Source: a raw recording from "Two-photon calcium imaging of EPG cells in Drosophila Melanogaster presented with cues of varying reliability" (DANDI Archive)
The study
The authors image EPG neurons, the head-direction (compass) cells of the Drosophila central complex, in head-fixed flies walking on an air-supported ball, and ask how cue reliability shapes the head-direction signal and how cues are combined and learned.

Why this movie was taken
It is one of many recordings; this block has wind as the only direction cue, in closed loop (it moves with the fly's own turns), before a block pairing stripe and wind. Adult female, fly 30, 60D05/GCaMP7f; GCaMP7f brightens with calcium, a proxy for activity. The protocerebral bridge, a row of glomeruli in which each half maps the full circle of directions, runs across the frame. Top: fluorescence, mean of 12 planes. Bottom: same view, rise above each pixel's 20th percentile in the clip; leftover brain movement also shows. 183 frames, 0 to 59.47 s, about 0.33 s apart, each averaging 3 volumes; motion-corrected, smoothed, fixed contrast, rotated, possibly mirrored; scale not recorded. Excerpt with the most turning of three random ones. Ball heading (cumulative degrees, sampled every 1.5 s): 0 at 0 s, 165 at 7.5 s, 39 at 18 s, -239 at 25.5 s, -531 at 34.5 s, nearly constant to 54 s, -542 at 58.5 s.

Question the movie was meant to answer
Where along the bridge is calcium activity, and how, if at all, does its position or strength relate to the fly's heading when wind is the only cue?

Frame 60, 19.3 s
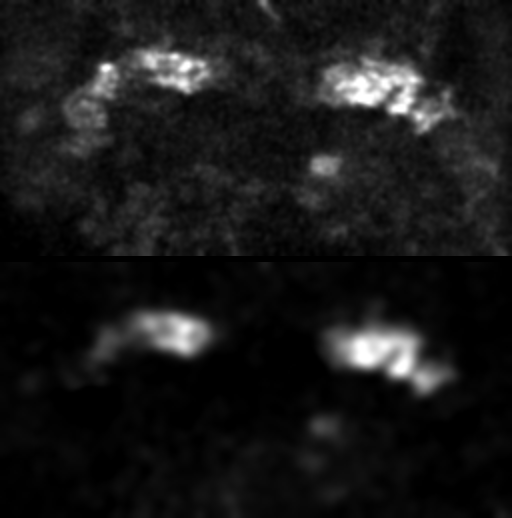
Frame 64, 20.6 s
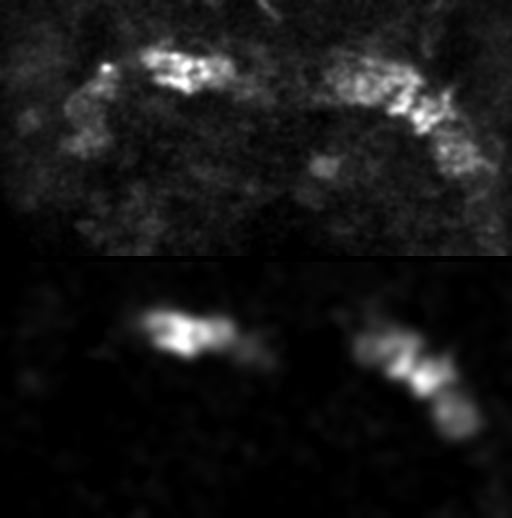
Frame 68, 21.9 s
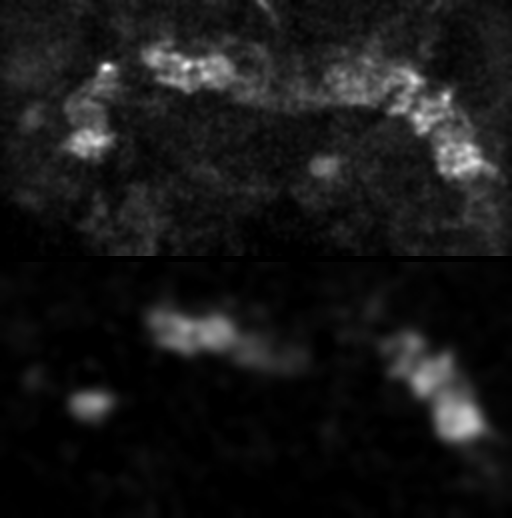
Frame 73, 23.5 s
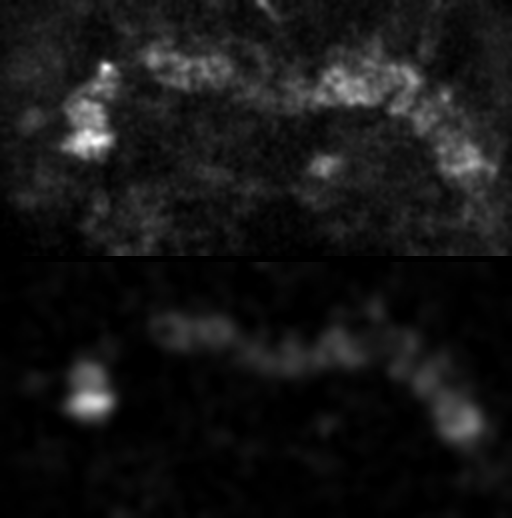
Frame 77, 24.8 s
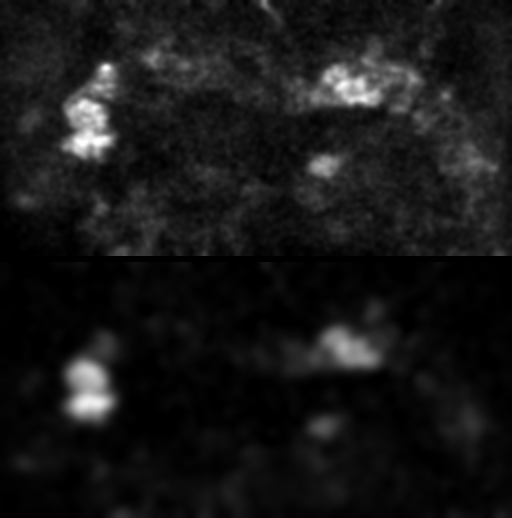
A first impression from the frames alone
After the first fast turn, the catch-up looks more like a cross-fade between old and new positions than a moving bump. Seen: at 21.9 to 23.5 s EPG calcium is low and spread over much of the ring. The left inner group (old position) fades while the left outermost pair brightens. On the right, the far-outer glomerulus fades while the main group rises. The medial glomeruli between them never form a strong peak. By 24.8 s there is one compact bump about 60 degrees on, while heading changed only about 15 degrees (notes). Weak gain at the seam does not explain this: at 55.5 to 57.5 s the bump sits near the same seam, sharp and strong, with the left outermost glomerulus near the top of the display. Inference: two inputs may compete, with the bump partly re-formed at the direction set by the wind instead of being pushed through every intermediate position. In ring-attractor theory and other fly work, bumps can either flow or jump when inputs conflict. GCaMP decay of the old position could mimic a cross-fade.

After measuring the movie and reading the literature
Compass bump slides through midline, not cross-fades
In one event in one fly, the compass signal after a fast turn became broad and weak and lagged the fly's heading, but once each bridge segment is scaled to its own brightness range it is better described as sliding through the positions in between than as fading out in one place and in at another.

First, what could not be tested: the wind-source angle, a no-cue block and the original volume rate were not available. The proposed cause, competition with a wind-set position, is therefore untested. What can be tested is the form of the movement, in one event in one fly.

EPG compass cells carry a bump of activity that appears in each half of the bridge. After a fast turn the reader saw the old position fade and a new one brighten with little between. The weak, broad phase is real: R falls to 0.32 against 0.67, and the bump moves about 116 degrees while the fly turns about 36.

The gap between old and new is mainly display. Medial ROIs have a small brightness range, yet 3 of 3 tested reach 0.72-0.98 of the level they show at 55.5-57.5 s, when a strong bump sits there, at frames 69-73, between the old peaks (65-66) and the new (77-84).

A mixture of averaged old and new profiles cannot produce this. Its medial excess is 0.12-0.19 in 3 of 3 endpoint choices; the largest in 24 simulated cross-fades was 0.076. Equal-shape fits also favour movement, raw 0.099 vs 0.135 and deconvolved 0.119 vs 0.170.

Several measurements went the other way. Raw single-frame empirical templates favour the fade in 4 of 5 endpoint choices on the mean profile and 5 of 5 on the right half. Across 11 overlapping windows in five movies, movement wins 11 raw but only 8 deconvolved; the three losses include both other turns of this movie. Neither model reaches noise, and the old position's tail is slow, so some leftover activity there is possible.

Two other wind-only flies crossed the seam in fast turns as continuous tracks. Both had broad phases at the end (R about 0.33 and 0.29). In rec_15981999 bump and heading moved by similar amounts (117 vs 121 degrees), so broadening alone does not indicate re-formation. In rec_15981993 the bump moved much less than heading during the fastest turn, so faithful tracking is not claimed.

Averaging 3 volumes and 12 planes, the indicator, 2.5-pixel smoothing and one display scale can blur a moving bump into an apparent fade; they would not create the medial intermediate peak. The excerpt was picked for the most turning, so this event is not a random sample.

The source paper states smooth bump motion. Nothing new in kind remains: one lagging, weak, moving bump. Whether the lag is neural or partly indicator and sampling is open.

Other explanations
1) Cross-fade between a self-motion position and a wind-set position: about 8%. For: raw empirical-template fits, broad profile, slow tail at the old position. Against: medial excess above any simulated fade, deconvolved fits. 
2) Mixture, moving bump plus some activity left at the old position: about 7% as a distinct neural effect; not excluded, since the tail outlasts the fastest decays (1st-percentile tau 0.78 s). 
3) Lag entirely from indicator and sampling: about 15%, compatible with the moving-bump reading. A 1.6 s low-pass of heading minimises offset scatter (16.7 deg), but at 0.8 s an offset of about 50-60 deg remains at frames 70-72. 
4) Movement or focus artefact: under 3%; left/right profiles correlate 0.91.

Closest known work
Nearest: PMC12321575 (opened, passages), same data and circuit; smooth bump motion stated. What is left is only a detailed look at one lagging turn, nothing new in kind. 
PMC5440168 (opened, passages): P-EN spikes lag turns by about 0.12 s and P-EN bumps in the bridge lag EPG; does not concern wind or seconds-long catch-up. 
PMC10060160 (opened, passages): mouse head-direction network gain covaries with reset speed after cue shifts; different species and imposed conflict. 
PMC5306390, PMC9286743 (not opened, search abstracts): fly ring-attractor models. 
Fly flow-versus-jump optogenetics: recalled, not found by search, not used as evidence.

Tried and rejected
Data-learned phases were uneven; even anatomical spacing was used. 

Equal-shape fits over all 11 windows in 5 movies (some overlap): moving bump better in 11 of 11 raw but 8 of 11 deconvolved. The 3 deconvolved losses are the first turn (0.101 vs 0.084) and second turn (0.123 vs 0.115) of this movie and the stripe movie (0.298 vs 0.268). Several raw wins are marginal (0.091 vs 0.092). 

A check raw empirical templates resembled its simulated fade; a check added a better-matched simulation. The simulation assumes a bump shape, and the amplitude and path are set from this event.

